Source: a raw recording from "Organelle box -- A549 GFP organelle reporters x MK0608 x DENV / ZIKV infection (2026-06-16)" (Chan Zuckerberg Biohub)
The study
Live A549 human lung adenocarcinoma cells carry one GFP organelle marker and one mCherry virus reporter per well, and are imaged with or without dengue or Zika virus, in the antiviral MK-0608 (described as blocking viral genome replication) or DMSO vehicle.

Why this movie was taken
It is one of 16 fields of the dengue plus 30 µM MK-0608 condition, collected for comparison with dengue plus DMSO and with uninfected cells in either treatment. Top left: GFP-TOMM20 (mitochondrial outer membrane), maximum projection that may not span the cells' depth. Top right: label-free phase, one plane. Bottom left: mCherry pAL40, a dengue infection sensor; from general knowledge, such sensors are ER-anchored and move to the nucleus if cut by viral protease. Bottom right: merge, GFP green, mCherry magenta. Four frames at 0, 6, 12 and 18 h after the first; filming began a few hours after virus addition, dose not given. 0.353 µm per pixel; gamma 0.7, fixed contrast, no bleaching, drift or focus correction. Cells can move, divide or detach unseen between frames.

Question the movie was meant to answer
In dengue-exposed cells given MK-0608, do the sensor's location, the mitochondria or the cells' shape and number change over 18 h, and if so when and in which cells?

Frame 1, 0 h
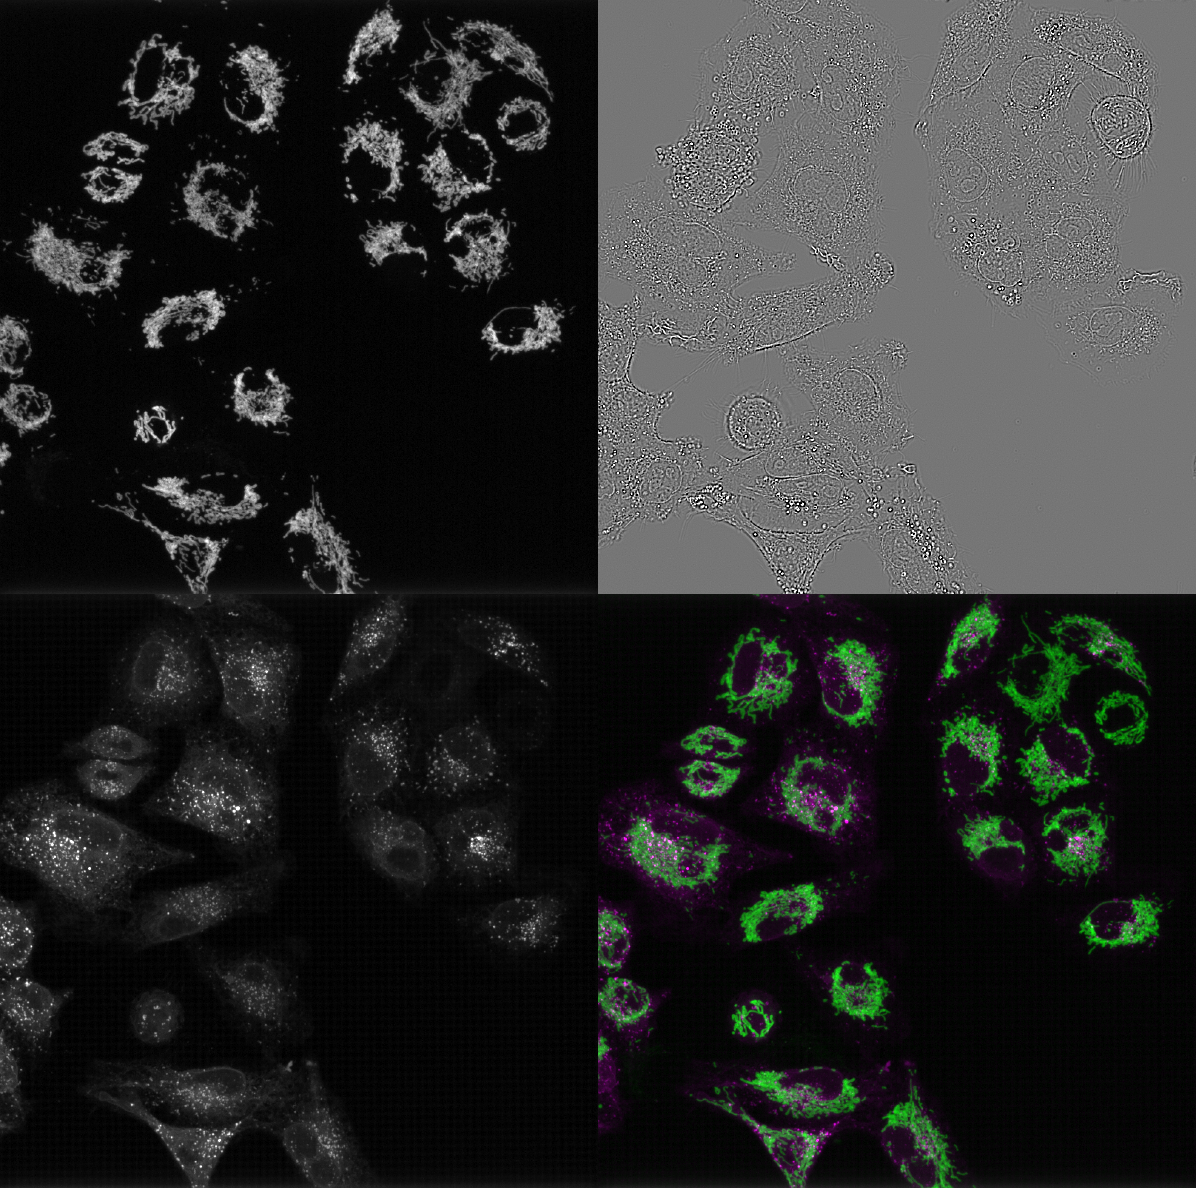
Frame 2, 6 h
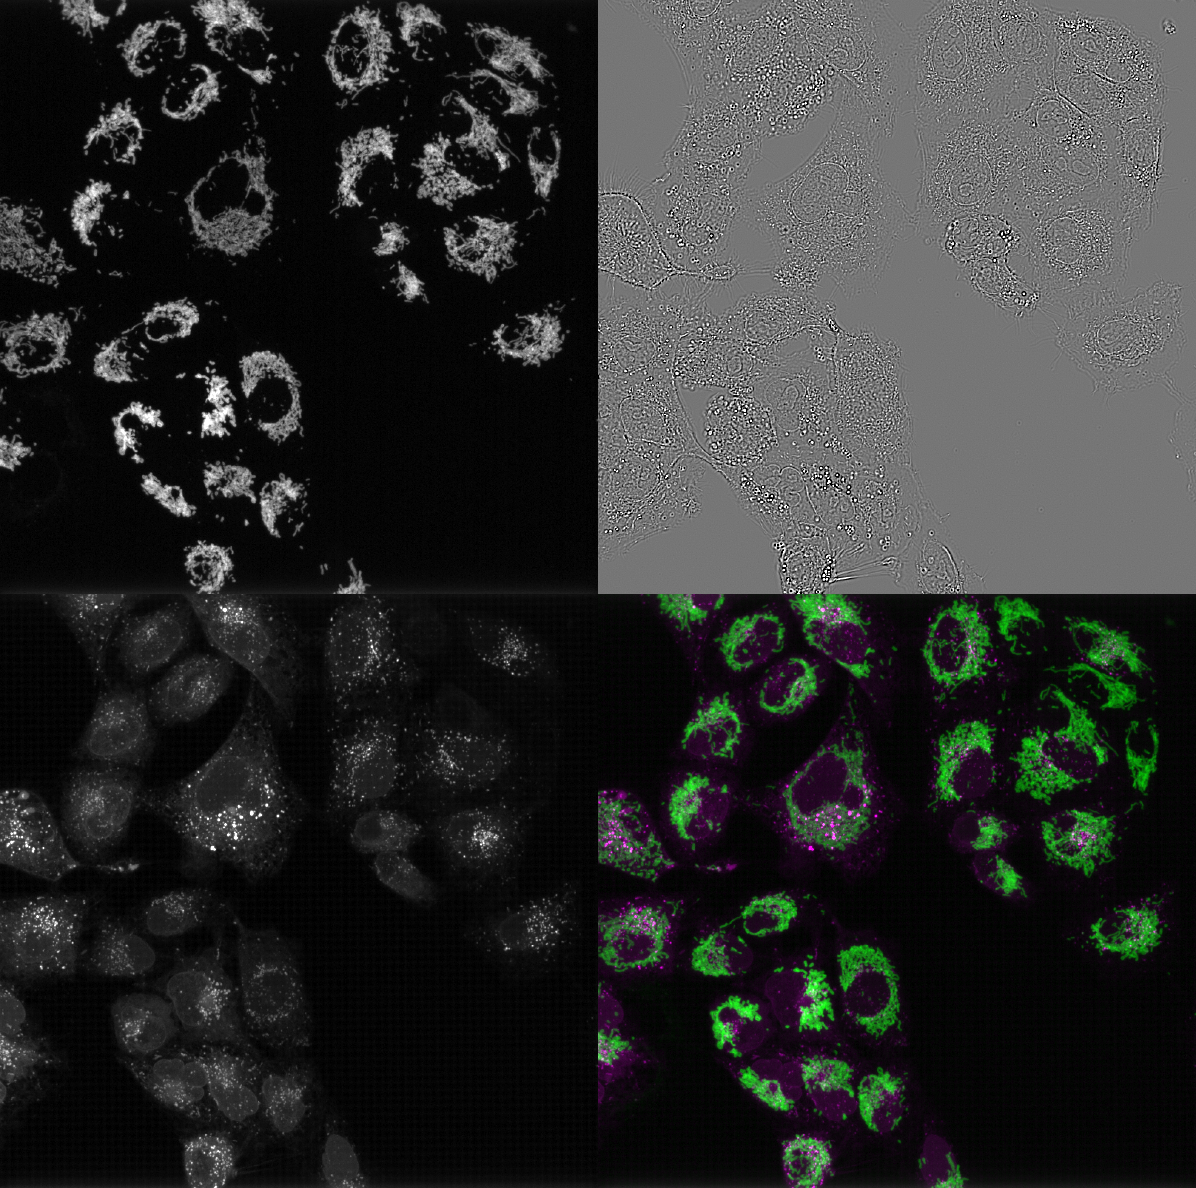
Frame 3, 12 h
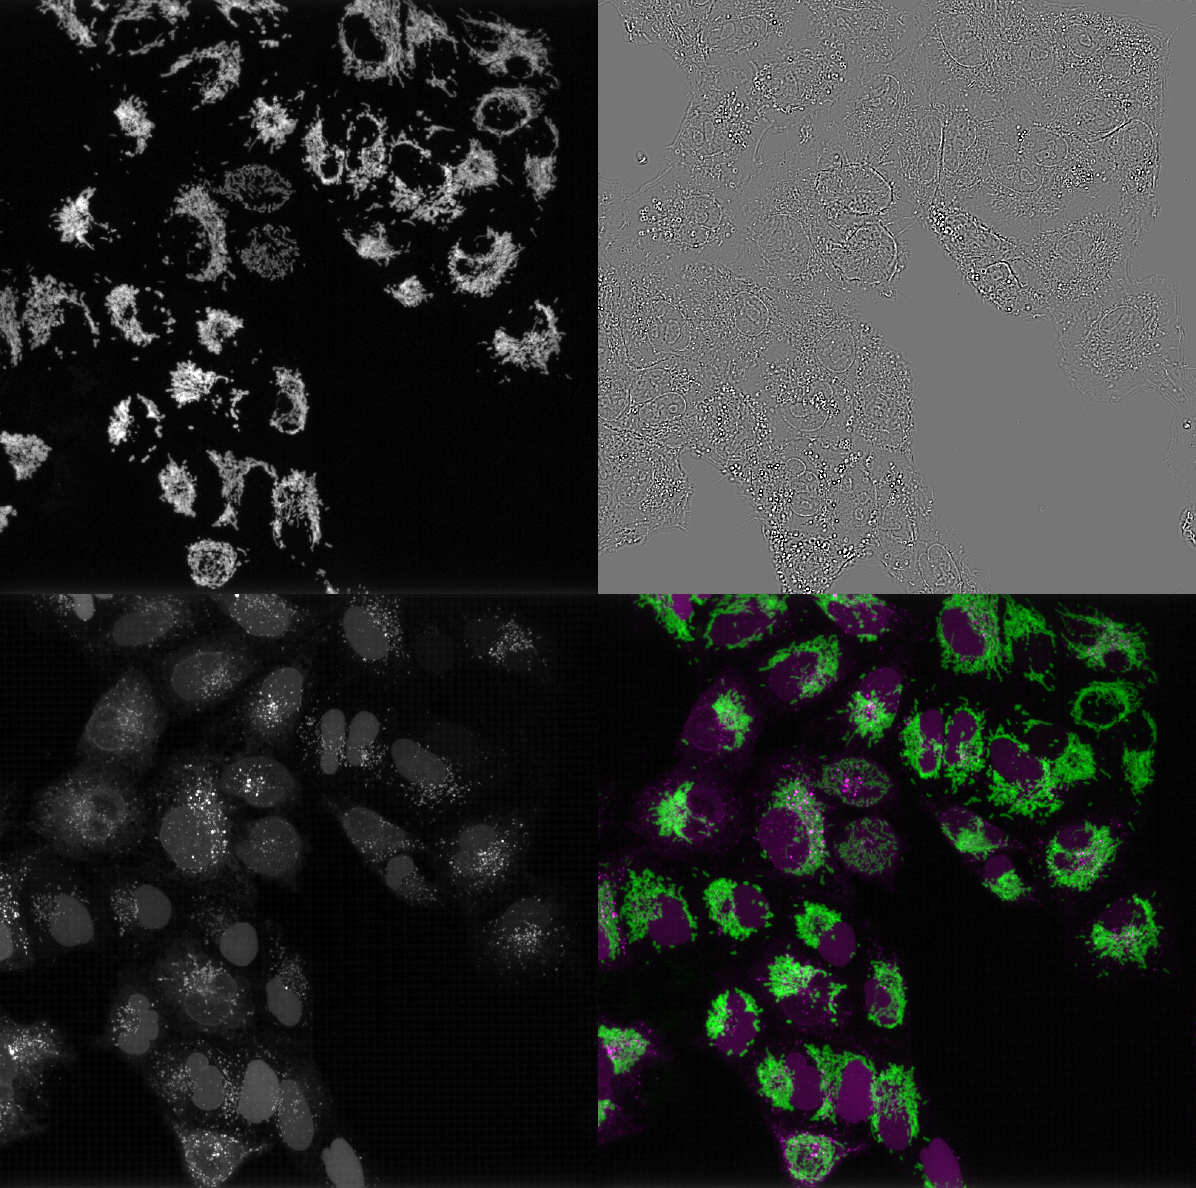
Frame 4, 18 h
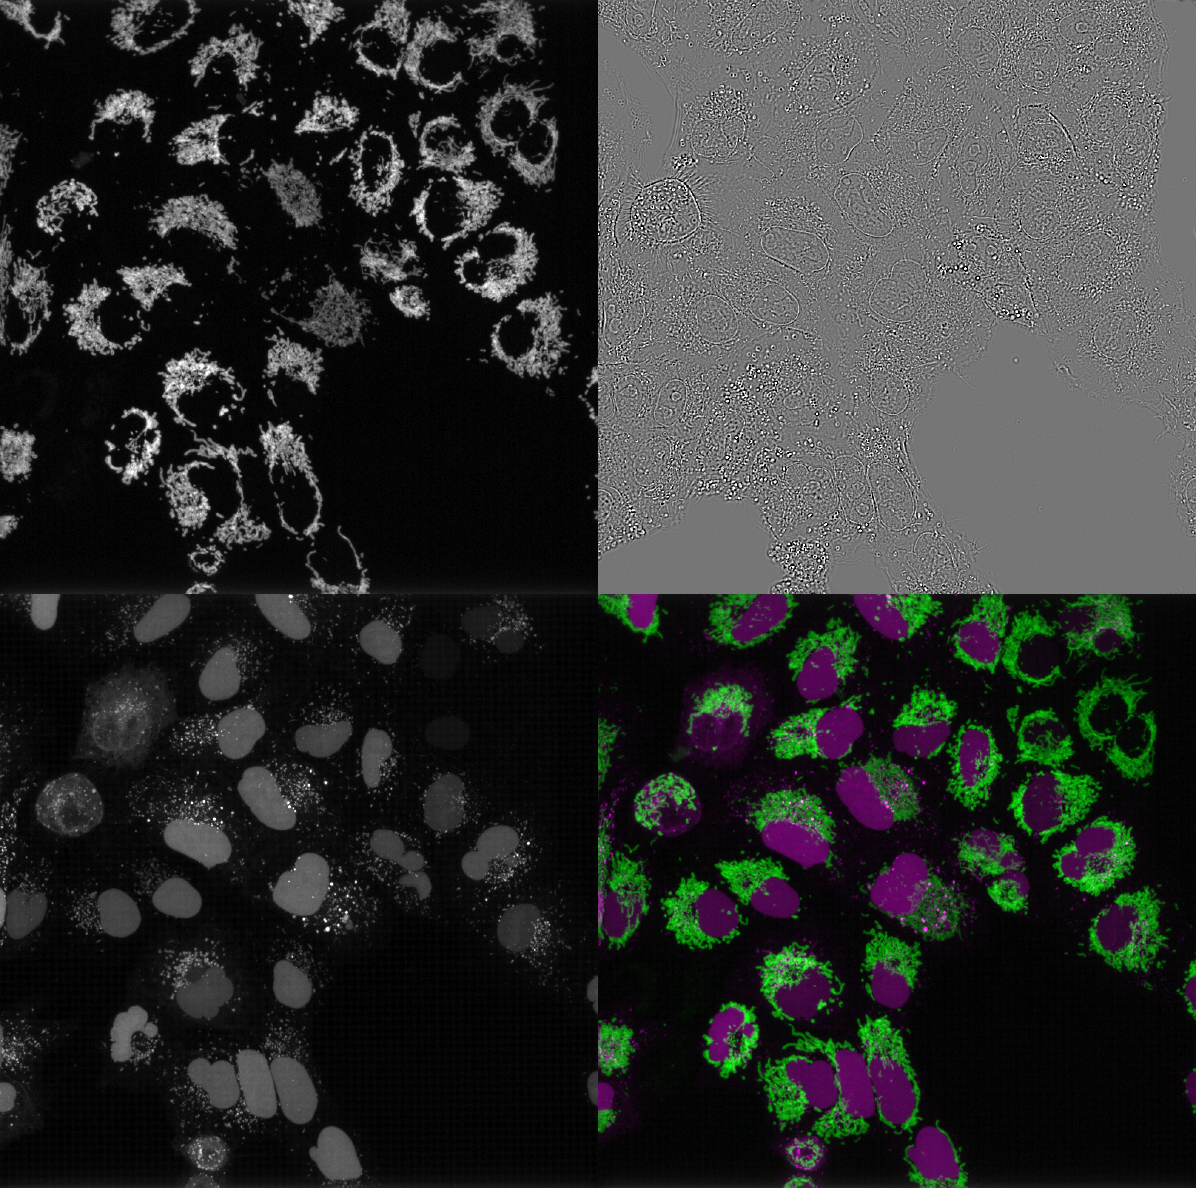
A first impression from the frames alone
The dengue sensor is cleaved in nearly every expressing cell despite 30 µM MK-0608, late rather than not at all. Seen: a few nuclei fill with mCherry by 6 h, most by 12 h and almost all by 18 h. Notes from other fields report cytoplasmic sensor in uninfected cells with or without drug, and a dengue-DMSO field about six hours ahead. Established: a chain-terminating nucleoside analogue should block genome amplification but not translation of incoming RNA. Inference: near-complete cleavage means residual replication, late drug addition, or a sensor so sensitive that protease from input genomes is enough. The last case would make this readout poor for judging replication inhibitors, because it saturates.

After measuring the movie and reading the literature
Antiviral well shows delayed, not prevented, sensor cleavage
In two imaged fields of one well of dengue-exposed lung cells given the antiviral MK-0608, a sensor of viral protease still moved into the nucleus in 78 of 87 cells by 18 hours, about five to six hours later than in two fields of the one well without the drug.

Dengue makes a protease that cuts its own polyprotein. In these A549 cells a red sensor sits in the cytoplasm and, from general knowledge of its class, enters the nucleus when cut. The first reader saw this happen late but almost everywhere in cells given 30 µM MK-0608, a drug meant to block genome copying.

The limits come first. There is one well per condition, virus dose and drug-addition time are not recorded, and nothing here measures viral RNA or protease. The drug as cause, and the source of the protease, are therefore untested.

The observation holds. Cells with more than twice as much nuclear as cytoplasmic sensor number 0/17, 2/26, 18/29 and 30/32 at 0, 6, 12 and 18 h in the main field, and 48/55 at 18 h in a second field of the same well. Two untreated dengue fields switch earlier: 13/30 and 14/29 at 6 h, 43/45 and 42/44 at 12 h. Uninfected cells show no trend with drug (3/20 to 3/25) or without (2/20 to 0/28). Nuclear gain mirrors cytoplasmic loss, which focus, bleaching, display or projection would not produce in dengue wells only. Varying the measurement leaves 18 h counts and well order intact, but the main field's 12 h count ranges from 13/29 to 23/29, so 'most by 12 h' is soft. The reported left-to-right order is not detected.

The drug well lags by 5.2-6.2 h, interpolated between 6 h frames. It is not a pure shift: 9/87 cells remain below threshold at 18 h against 2/90, and peak sensor loss is slower.

The interpretation is partly supported. I favour incomplete inhibition, at about 55%: protease builds up later and a cumulative sensor hides the reduction. Sensor loss accelerates through 18 h, firmly in one field and weakly in the other, and reported EC50 values of 5-15 µM make an incomplete block plausible. Input-genome translation alone is possible, given the early replicon peak, and linear protease accumulation could also accelerate cleavage. Unequal virus dose between wells is equally open.

The nearest opened paper used a protease sensor to score a sister nucleoside and saw dose-dependent suppression. A related reporter gives similar untreated timing, and MK-0608 acts on dengue in A549 at 24 h after pretreatment. What remains new is a time course in single wells: onset time separated these two wells better than the final fraction. Replicate wells, RNA counts and an addition-time series would decide the cause.

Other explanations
1. Translation of incoming genomes alone, replication truly blocked (about 18%). For: dengue replicon review describes an early luciferase peak in the first 10 h attributed to input RNA; cleavage is cumulative. Against: sensor silent at 6 h, cleavage fastest at 12-18 h. Not excluded.
2. Well differences in virus dose or cell density, not drug (about 20%). For: one well per arm, dose unrecorded; main field sparse (mitochondrial area fraction 0.16-0.24 vs 0.20-0.33 in C2). Against: D2_3 is dense (0.18-0.35) and lags too. Fields of one well cannot refute it.
3. Late drug addition or poor drug activation in A549: would be a cause of the favoured explanation; addition time not in the record.
4. Drug lowers sensor expression or nuclear import (<5%): N/C would not simply be delayed; nuclear signal in D2 at 18 h (0.184, 0.199) equals C2 at 12 h (0.186, 0.191).
5. Non-viral relocation by drug or imaging: not supported, B2_7 3/20 to 3/25 and A2_6 2/20 to 0/28.
6. Focus, bleaching, projection or display: cannot give nuclear gain with cytoplasmic loss only in dengue wells.

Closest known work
Nearest: PMC5697845 (opened), DENPADS, an NS3-cleaved nuclear Cre sensor in BHK-21 cells. The sister nucleoside 2'-C-methyladenosine lowers the signal dose-dependently at m.o.i. 5, matching virus yield. Same principle (2'-C-methyl adenosine scored by a protease sensor); differs in using an end point, another cell and compound, and in seeing suppression.
PMC9640912 (opened), FlavER: ER-anchored NLS reporter in U2OS, MOI 10; translocation from ~8 h, half-maximum ~14 h, none in mock. Same readout without drug; no replication inhibitor in the passages read.
PMC12928577 (opened): MK-0608 active on DENV2 in A549, MOI 2, 24 h, antigen stain, 2 h pretreatment. Same drug, cell and virus family; other readout; IC50 table not seen.
PMC4862633 (opened): same drug on Zika in Vero; addition can wait to ~10 h; cites 5-15 µM EC50 for other flaviviruses.
PMC4885077 (opened): early input-RNA luciferase peak.
PMC7851548 (Pahmeier 2021): not openable.
Left as new: only the time course, a 5-6 h lag with a near-equal end point for this drug and sensor, in one well per arm.

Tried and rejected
Automated nuclear segmentation: unspecific when the sensor is uncleaved (positives in controls), so replaced by hand-placed nuclei. Spatial wave: not detected. Drug-only relocation: no trend in B2_7. Pure six-hour shift: D2 at 18 h is below C2 at 12 h, and peak cytoplasmic loss is lower. Robustness to percentile and pick jitter: 18 h counts and well order hold, 12 h counts do not. Two last searches were refused, so the literature on inhibitor-induced delay is incompletely searched.

